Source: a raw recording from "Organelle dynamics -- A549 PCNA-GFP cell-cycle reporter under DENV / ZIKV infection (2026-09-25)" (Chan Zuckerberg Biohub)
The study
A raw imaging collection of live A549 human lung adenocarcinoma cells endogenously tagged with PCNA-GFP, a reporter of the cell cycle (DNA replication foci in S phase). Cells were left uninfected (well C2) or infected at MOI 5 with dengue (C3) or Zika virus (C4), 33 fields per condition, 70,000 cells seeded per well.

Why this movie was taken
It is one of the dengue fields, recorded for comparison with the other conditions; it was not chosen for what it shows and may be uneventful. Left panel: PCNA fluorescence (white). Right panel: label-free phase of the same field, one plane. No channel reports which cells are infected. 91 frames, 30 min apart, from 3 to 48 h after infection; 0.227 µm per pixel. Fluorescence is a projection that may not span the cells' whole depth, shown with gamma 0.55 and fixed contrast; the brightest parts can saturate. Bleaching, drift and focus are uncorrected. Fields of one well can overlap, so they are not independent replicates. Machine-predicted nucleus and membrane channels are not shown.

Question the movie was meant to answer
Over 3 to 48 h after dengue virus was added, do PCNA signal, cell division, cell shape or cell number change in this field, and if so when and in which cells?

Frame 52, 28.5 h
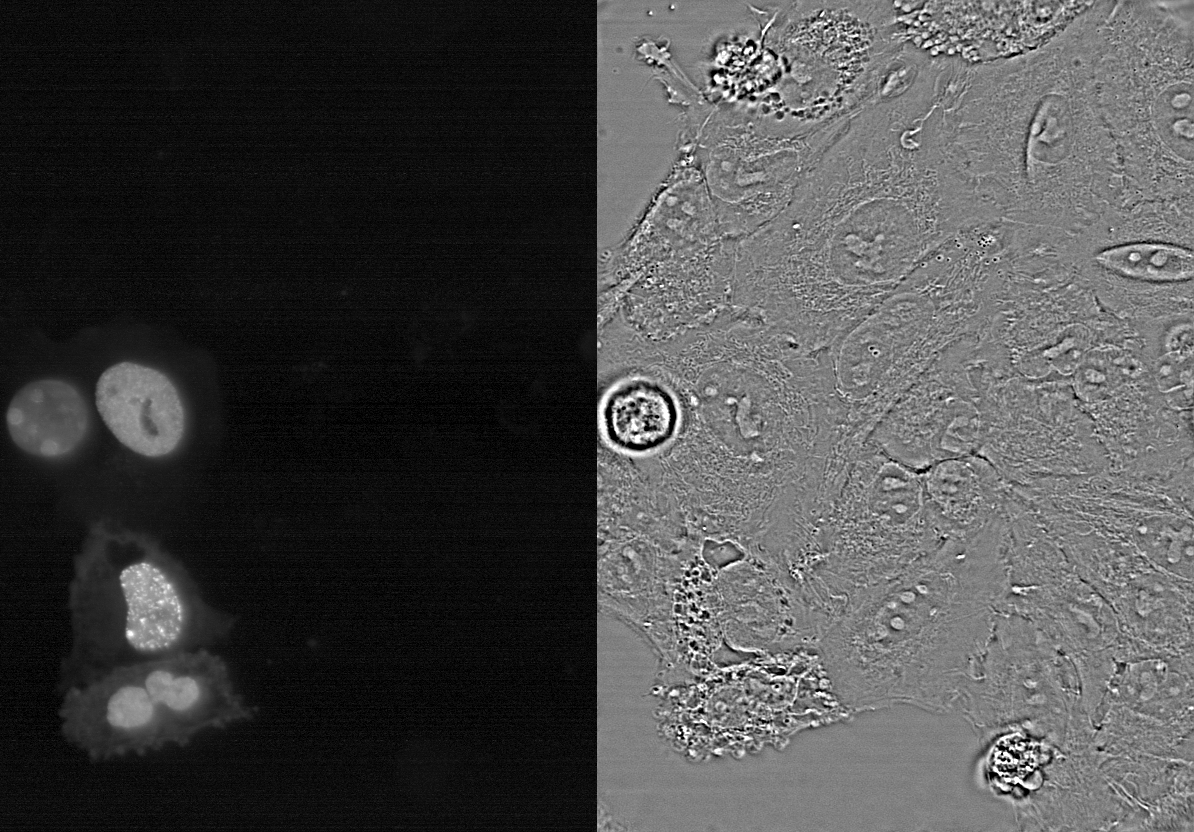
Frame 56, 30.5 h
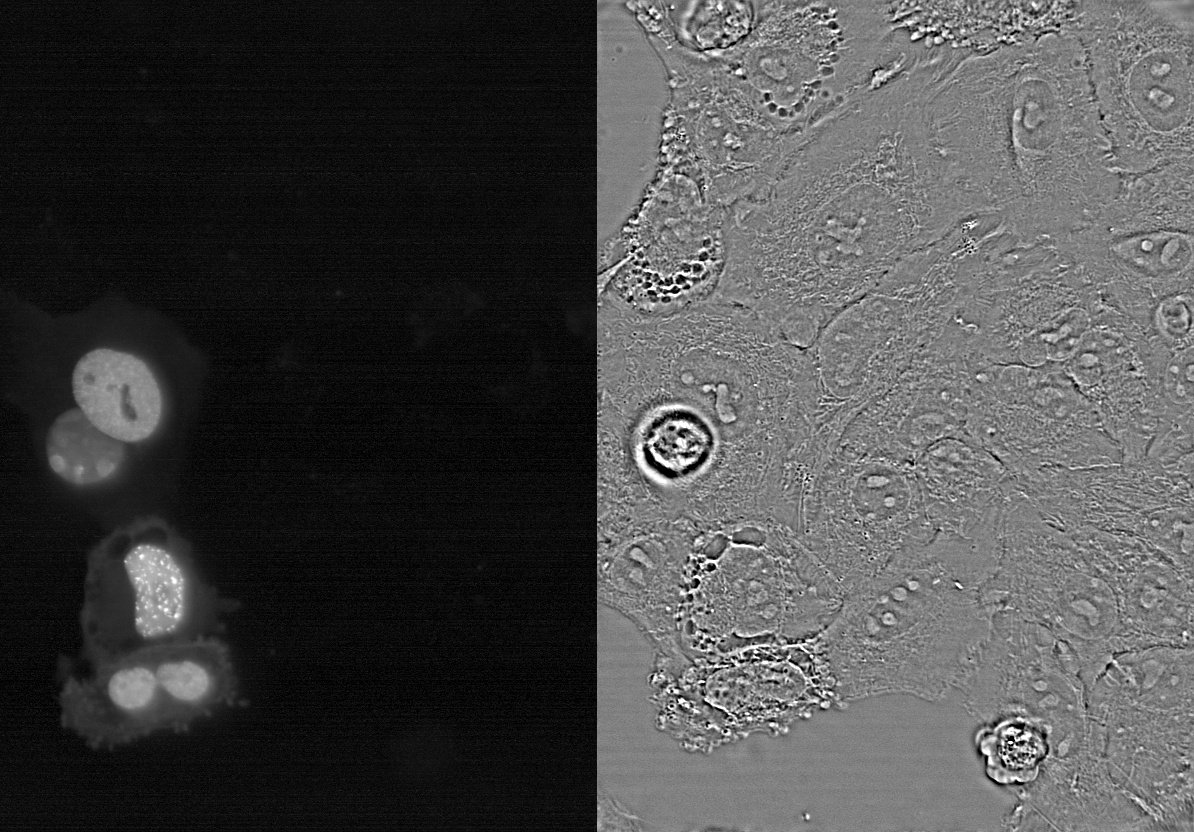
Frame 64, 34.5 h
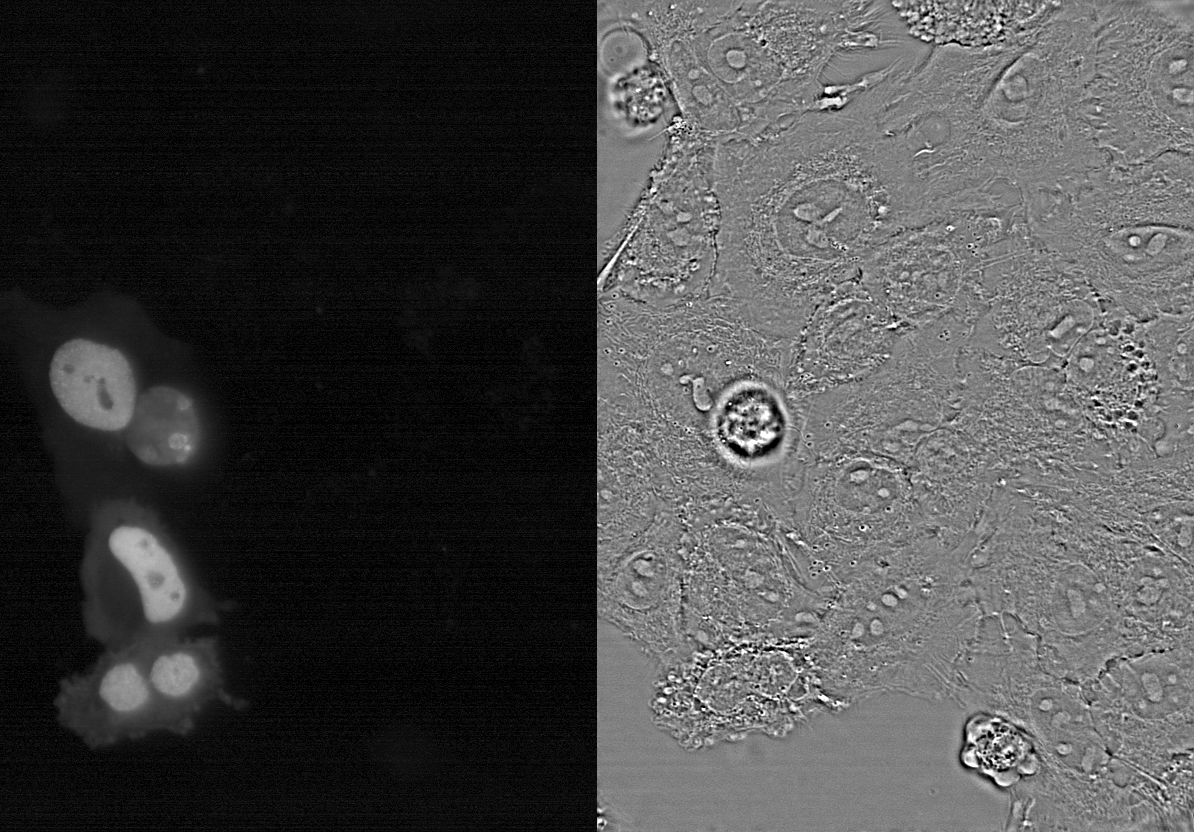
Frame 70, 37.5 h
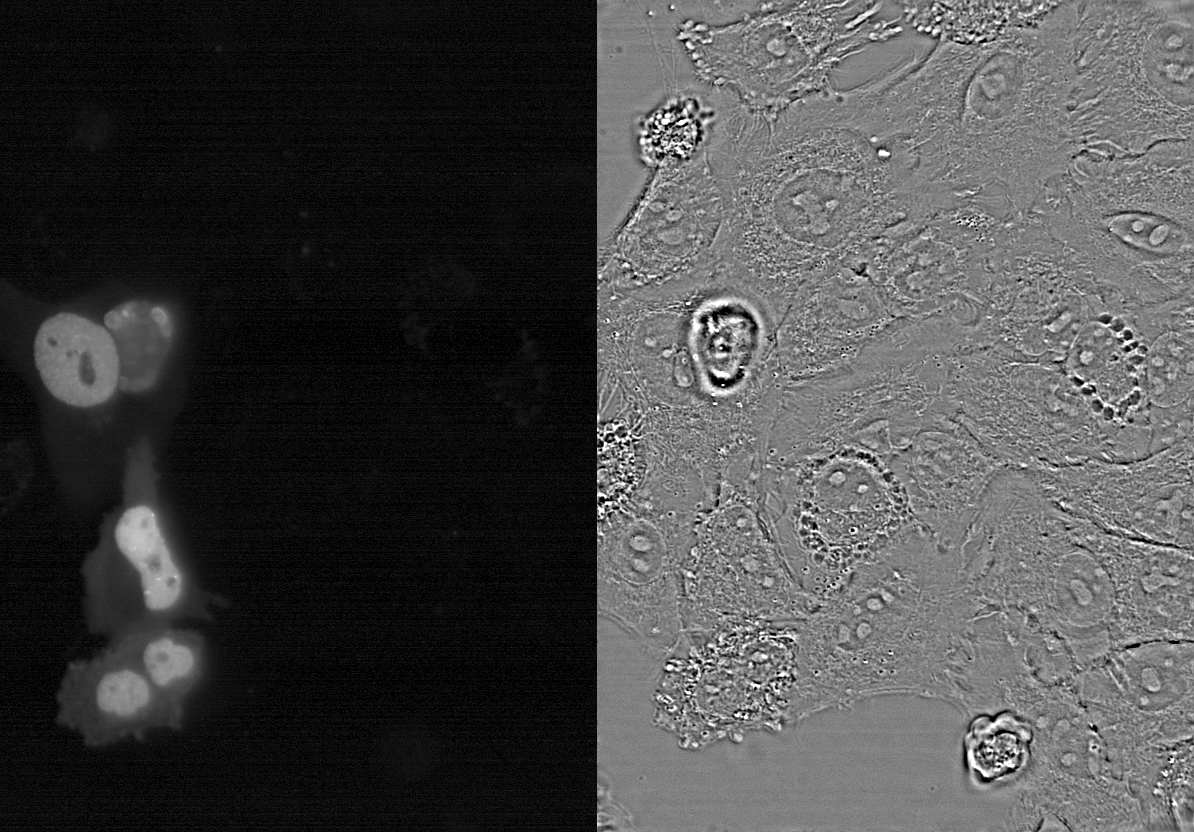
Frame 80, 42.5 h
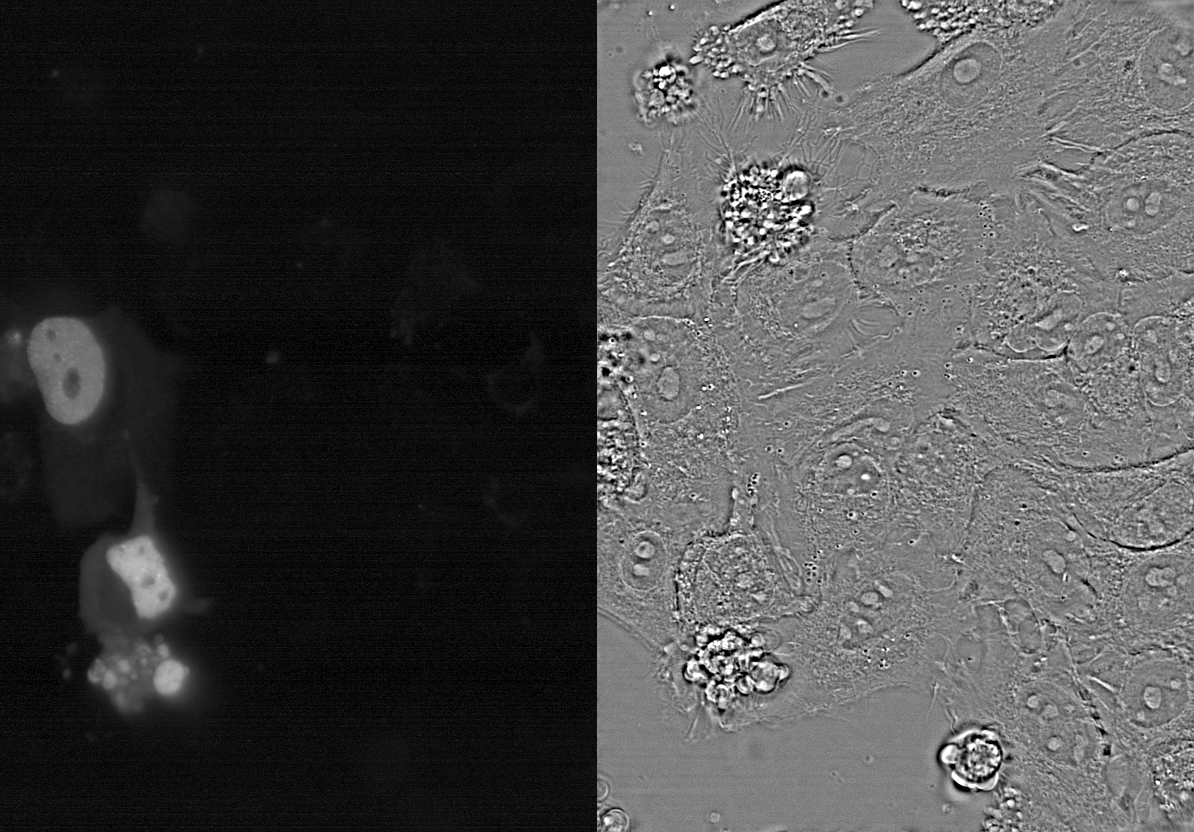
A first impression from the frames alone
A PCNA-bearing apoptotic sphere circles the partner's nucleus for about 12 h, develops ring-like inclusions, and may have been engulfed. Seen: after death at 23.5-24 h the remnant becomes a smooth sphere by 26-27 h. It touches the survivor's nucleus at 30 h, passes below it, lies on the other side by 34.5-36 h, overlaps it by 39 h and is on its outer side by 40 h. At 34.5-37.5 h it contains hollow PCNA rings and bright puncta, and the sphere deforms at 37.5-39 h. Established: epithelial cells can engulf apoptotic neighbours, and GFP dims in acidic compartments. Inference: the path around one nucleus suggests carriage inside or firmly on the survivor, with slow acidification if inside. PCNA rings may mark condensed chromatin or residual membrane bodies. Uptake by the probable sister would be a route for passing viral material, but this is speculation. The survivor dies about 24 h after the remnant formed.

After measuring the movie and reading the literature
Dead-cell ball moves around a neighbour's nucleus
In one dengue-treated culture field, the ball left by one dead cell moved about halfway round a living neighbour's nucleus and then back across it over about 12 hours; whether it was on or inside that neighbour could not be tested.

What could not be tested comes first: whether the ball was on, under or inside the survivor. That needs depth or a membrane label, and the movie has neither. Virus dependence is untested too, since the two control fields surveyed contained no large corpses.

The first reader's description holds for the one remnant it concerns (1 of 1). The left labelled cell dies at 23.5-24 h and rounds into a ball 17-18 µm across. From 28 to 37.5 h it travels about 200° round the neighbour's nucleus, then crosses it and is back on the left by 40.5 h. The path is about 85 µm, against about 5 µm of whole-image shift. Phase and fluorescence agree, so projection did not create the movement, but it cannot say what lies above what. The rings are visible from about 29-30 h and probably coat condensed nuclear fragments, an inference without a DNA dye.

The reader proposed carriage inside or firmly on the survivor, with slow acidification if inside. Carriage is plausible. Slow acidification is not supported: relative to the survivor's nucleus the ball fluctuates between 0.40 and 0.53 from 27 to 40.5 h, ending about 20% lower, then falls to 0.16 by 41.5 h as its halo disappears. At the field edge this could be lysis, flattening, uptake or partial exit.

Evidence for outside: the halo, the position at the carrier's margin at 34-36.5 h, and one external example. In dengue field 0269 a ring-bearing remnant changed sides around a nucleus; when that carrier collapsed, a remnant was left as a separate ball (1 of 1 carrier, continuity by eye). Evidence against: the nucleus becomes rounder as the ball abuts it and flatter and dimmer at 40-41 h; both nucleolus and ball contents are visible in one phase plane; and the 0269 remnant lost its halo although later outside, so halo is a weak guide. The main survivor's own death was not informative.

I favour surface attachment with dragging (about 60%), over engulfment throughout (22%), late uptake or lysis (12%) and a position under or between cells (5%). A shorter example occurs in the Zika field, making 2 of 5 other movies opened.

The nearest paper opened, PMC10837083, shows epithelial uptake of dying cells in a bacterial infection. What remains new is only one followed path, probably ordinary adhesion and cell movement.

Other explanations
1. Engulfed by the survivor throughout (about 22%). For: long stay by the nucleus, rounding and late flattening of the nucleus, epithelial uptake is established. Against: no steady GFP loss, persistent halo, position at the cell edge, separate remnant after carrier death in 0269 (1 of 1). A vacuole that does not acidify is not excluded.
2. Outside first, then taken up, flattened or lysed near 40.5-41 h (about 12%). For: halo and fluorescence fall together, granular material then lies beside a flattened nucleus. Against: at the field edge, partial exit of the sphere or a vacuolated neighbour could give the same picture.
3. Under the cell or between cells (about 5%). One phase plane cannot exclude it.
4. Drift or duplicated frames (about 1%). Drift is too small.
Rings: PCNA shells on condensed nuclear fragments is the likely reading; no DNA dye, untested. Passing of virus: untested, infection is not reported. Sister relation: no division seen, unproven.

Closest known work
Nearest opened: PMC10837083 (passages only). Neighbouring gut epithelial cells take up dying cells in Salmonella infection, with dead-cell material in compartments next to the nucleus. Same: infected epithelium and dead-cell cargo beside a neighbour's nucleus. Differs: bacteria, fixed tissue and organoids in the passages read, and uptake shown there but not here. What is left as new is only the followed path of 1 whole remnant (plus 2 shorter examples by eye).
Not opened, abstracts only: PMC7448217, airway epithelial cells engulf apoptotic cells; PMC5719076, large phagosomes in macrophages move persistently to the nucleus (much smaller bodies); PMC9512794, movement and rotation of single phagosomes linked to degradation; PMC7563411 and PMC10907354, crescent outer nucleus in cell-in-cell structures, not seen here; PMC5624876, time-lapse of cell-in-cell stages.
No paper in 6 searches describes a whole corpse circling a neighbour's nucleus. Surface particle movement was not searched for.

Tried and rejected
Slow acidification: not supported, since the ratio shows no steady fall to 40.5 h, though the nucleus is an imperfect bleaching reference because its PCNA varies with the cell cycle, and a drop of about 20% between end points remains. Stage drift: rejected. First nuclear segmentation merged the sphere at frames 68-72; redone with a higher threshold, some merging may remain. Automatic ring tracking failed at frame 47 and from frame 77; not used. Frame 91 as an inside/outside test: not decisive. Correction to my first draft: the sphere abuts rather than overlaps the nucleus at about 35-36 h, so overlap was not continuous for eight hours; the 0269 and Zika remnants were judged by eye, not tracked.

Could the projection have produced it? The movement, no: phase and fluorescence show the same path. The apparent overlap and the hidden sphere at 39 h, yes: a projection cannot separate above, inside and below. Limited depth may also cause the brightness fluctuations and the dimmer nuclear patch. Gamma was inverted; saturation affects the bright fragments early on. No averaging or frame skipping was used for the main track.

